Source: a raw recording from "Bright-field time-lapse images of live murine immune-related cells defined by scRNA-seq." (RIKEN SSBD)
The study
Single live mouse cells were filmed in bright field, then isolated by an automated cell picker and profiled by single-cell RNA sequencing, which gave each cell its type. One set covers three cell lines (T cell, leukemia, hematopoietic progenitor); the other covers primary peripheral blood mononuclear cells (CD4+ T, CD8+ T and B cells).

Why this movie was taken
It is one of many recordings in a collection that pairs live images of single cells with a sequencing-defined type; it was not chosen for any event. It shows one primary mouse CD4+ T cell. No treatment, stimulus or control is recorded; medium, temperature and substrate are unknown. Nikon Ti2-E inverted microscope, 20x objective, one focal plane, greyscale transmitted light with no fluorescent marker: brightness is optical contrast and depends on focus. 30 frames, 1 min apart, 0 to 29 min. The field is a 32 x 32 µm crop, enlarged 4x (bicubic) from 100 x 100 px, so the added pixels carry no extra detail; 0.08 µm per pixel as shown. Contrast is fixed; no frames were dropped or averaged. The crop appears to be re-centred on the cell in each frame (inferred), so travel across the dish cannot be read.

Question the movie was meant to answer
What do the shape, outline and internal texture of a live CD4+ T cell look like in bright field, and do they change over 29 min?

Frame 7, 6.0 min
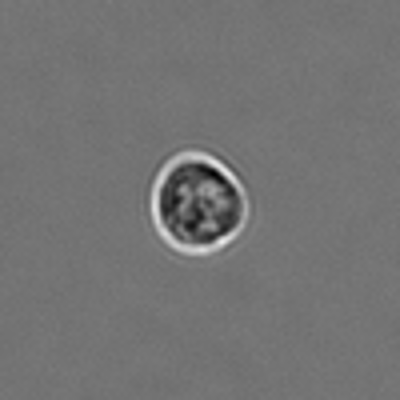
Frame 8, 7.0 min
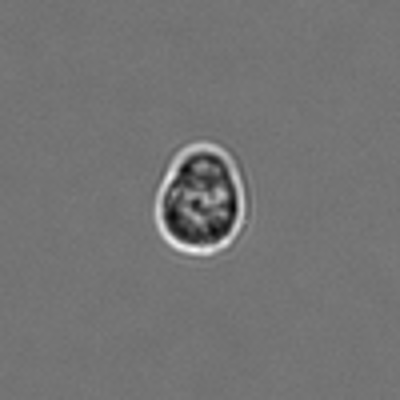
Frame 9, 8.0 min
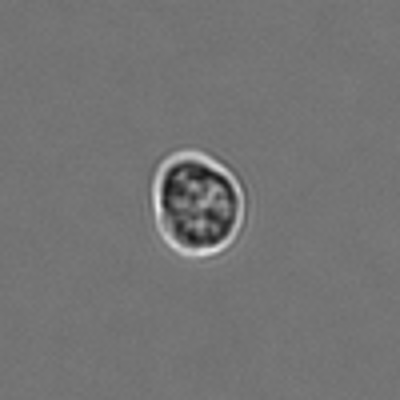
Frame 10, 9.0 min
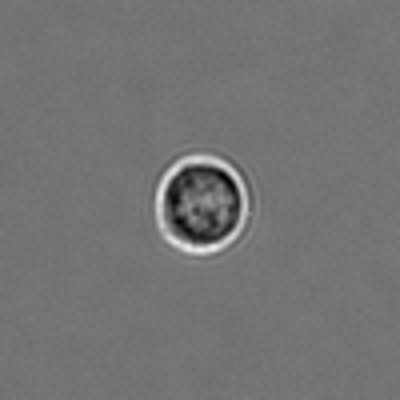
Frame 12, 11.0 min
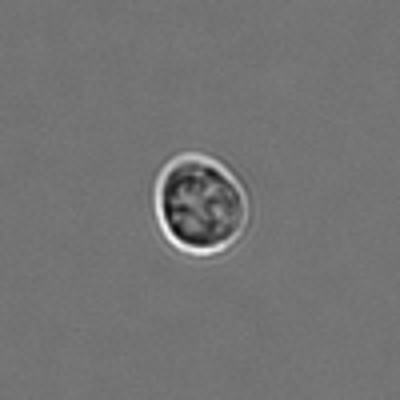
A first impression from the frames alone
The cell repeatedly loses its elongated shape, then rebuilds it with the narrow end in nearly the same place. The frames show the narrow pole at 7-8, 10-11, 13-16, 22 and 26 min, always on the same side of the cell. Nearly round forms at 9, 12, 18-19 and 24 min separate these episodes. The notes measured the axis as staying within about 25 degrees. Random yielding of a uniform cortex, or free rolling of a lopsided cell, should scatter the axis. Inference: a landmark outlasts the shape. Candidates are the centrosome with its attached nucleus, a stable ERM-rich or actin-rich cortical patch, or a small contact with the dish. A fixed outside cue such as flow or a gradient is also possible. This would be memory of an axis without lasting polarity.

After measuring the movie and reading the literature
One T cell keeps bulging toward one side
In 1 of 6 filmed blood cells, a mouse helper T cell, a blunt bulge came and went four or five times in half an hour and always returned to the same side of the image, but the cell kept a faint trace of that shape in between, and the cause is untested.

What could not be tested comes first. No centrosome, nucleus or cortex is labelled, the contact plane was not imaged, and no dead-cell or known same-dish control exists. The cause is therefore open.

What is seen, in 1 of 6 movies, is a primary CD4 T cell that pushes out a blunt narrow end, nearly rounds up, and does so again, four or five times in 29 min. Axis ratio peaks at 1.27, 1.18, 1.16, 1.26 and 1.12 and falls between most peaks to 1.03-1.05; a round CD4 cell sits at 1.03 with no preferred axis. The dip at 12 min reaches only 1.07.

The narrow end returns to one side. In 15 elongated frames the farthest point lies at 80-136 degrees, circular SD 16. Four strictly separated episodes point to 96, 105, 102 and 111 degrees, p=0.0001; the skewness pole gives p=0.0125, and looser cut-offs weaken the axis test to p=0.07. Three tracers agree and rotated frames are read back within about 1 degree. Recentring the crop cannot create a direction. Elongation does go with a dimmer halo (r -0.59), so height or focus changes too, but bright and dim frames point the same way.

Several results cut against the stronger reading. At 1-2 min the axis is near horizontal, so the bias begins after the movie does. The seven near-round frames after that still lean the same general way (p=0.005), so the shape is nearly, not wholly, lost, and a weak surviving shape could carry the direction. Drift of 15 degrees per minute or less also fits. None of the 5 other movies repeats the behaviour, including 2 CD4 cells that also deform. The three active CD4 cells lean toward the same part of the image (p=0.039, post hoc), which would suit an outside cue.

Area grows with elongation as expected if the body relaxes toward a sphere, rather than tips as a rigid egg (slope 0.31), but three other cells give slopes from -0.10 to 0.17, so this supports only this cell.

A lasting asymmetry inside the cell is my best guess, at about 45%; a dish contact and a shared cue have about 20% each. The nearest opened paper reports T cells that repeatedly bleb in the same area when microtubules are disrupted, and another finds that the centrosome biases first polarization. What is left as new is one measured untreated example. The record has no text on shape and no paper was found. The next step is pole direction in all deposited T cells against dish and stage coordinates, then labels.

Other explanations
1. Small dish contact or tether, about 20%. For: fixed image-frame direction; onset after 6 min could be attachment. Against: no visible tether. Contact plane not imaged; recentring hides travel. Not excluded.
2. Outside cue shared by cells (flow, tilt, gradient), about 20%. For: mean far points of the 3 active CD4 cells are 107, 67, 74 deg (R 0.95, p=0.039); six-cell axes p=0.051. Against: n=3, post hoc, and 2 of the 3 are individually unclustered. Plate label may be the sequencing plate, so a shared dish is not established.
3. One polarity that weakens but never fully resets and drifts slowly, or chance after choosing the feature by eye, about 12%. For: residual lean in near-round frames; drift of 15 deg/min or less fits. Against: no growth of angle with lag.
4. Optical, cropping or tracing artefact, about 3%. A translated crop cannot create a direction; the round cell shows none; the halo-brightness dipole is at about 203 deg, not at the pole; three tracers agree; direction is the same in bright and dim frames. One focal plane does hide the third dimension.
5. Rigid egg rocking out of view: disfavoured by the area slope, not fully excluded. In-plane rolling is untestable from texture, which decorrelates within 1 min (0.38 against 0.30).

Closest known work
Nearest: PMC2808253 (opened, passages). T cells on ICAM-1: nocodazole gives small uropod-like protrusions that form transiently and retract, and captions of Movies S5 and S7 report progressive blebs extending in the same area of the membrane. Same: repeated transient protrusion at one site of a T cell. Differs: drug-treated, adherent human CEM cells and lymphoblasts; no near-round intervals or direction statistics in the passages read. Left as new: a measured same-side return in one untreated (none recorded) primary mouse CD4 cell.
PMC12457651 (opened): after CXCL12 the actin cage of CEM T cells opens near the centrosome (median angle 37.5 deg, n=60). Same: an internal landmark biases the axis. Differs: first polarization after chemokine, not repeated re-elongation.
PMC7028084 (opened, passages): Arp3-knockdown mouse CTLs round up and bleb at the leading edge. Differs: knockdown effector CD8 cells; no return after rounding in the passages read.
PMC9337749 (opened, keyword passages): review of bleb positioning; no T cell pole memory found.
Not opened: PMC5532237 (blebs from concave regions, Dictyostelium); PMC10553818 (HL-60 guidance).

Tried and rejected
Threshold segmentation leaked at the dim lower-right halo; replaced by polar tracing (over-smooths) and ring tracing. In p6_1 the ring tracer cuts into the cell in some late low-contrast frames, so its episode directions are less reliable. Texture as a rotation test was uninformative. p7_42 as a same-dish direction control failed because it is round. My first version said the direction outlasts a lost shape; a check narrowed that. The last two literature searches were refused for quota, so the literature check is not exhaustive.

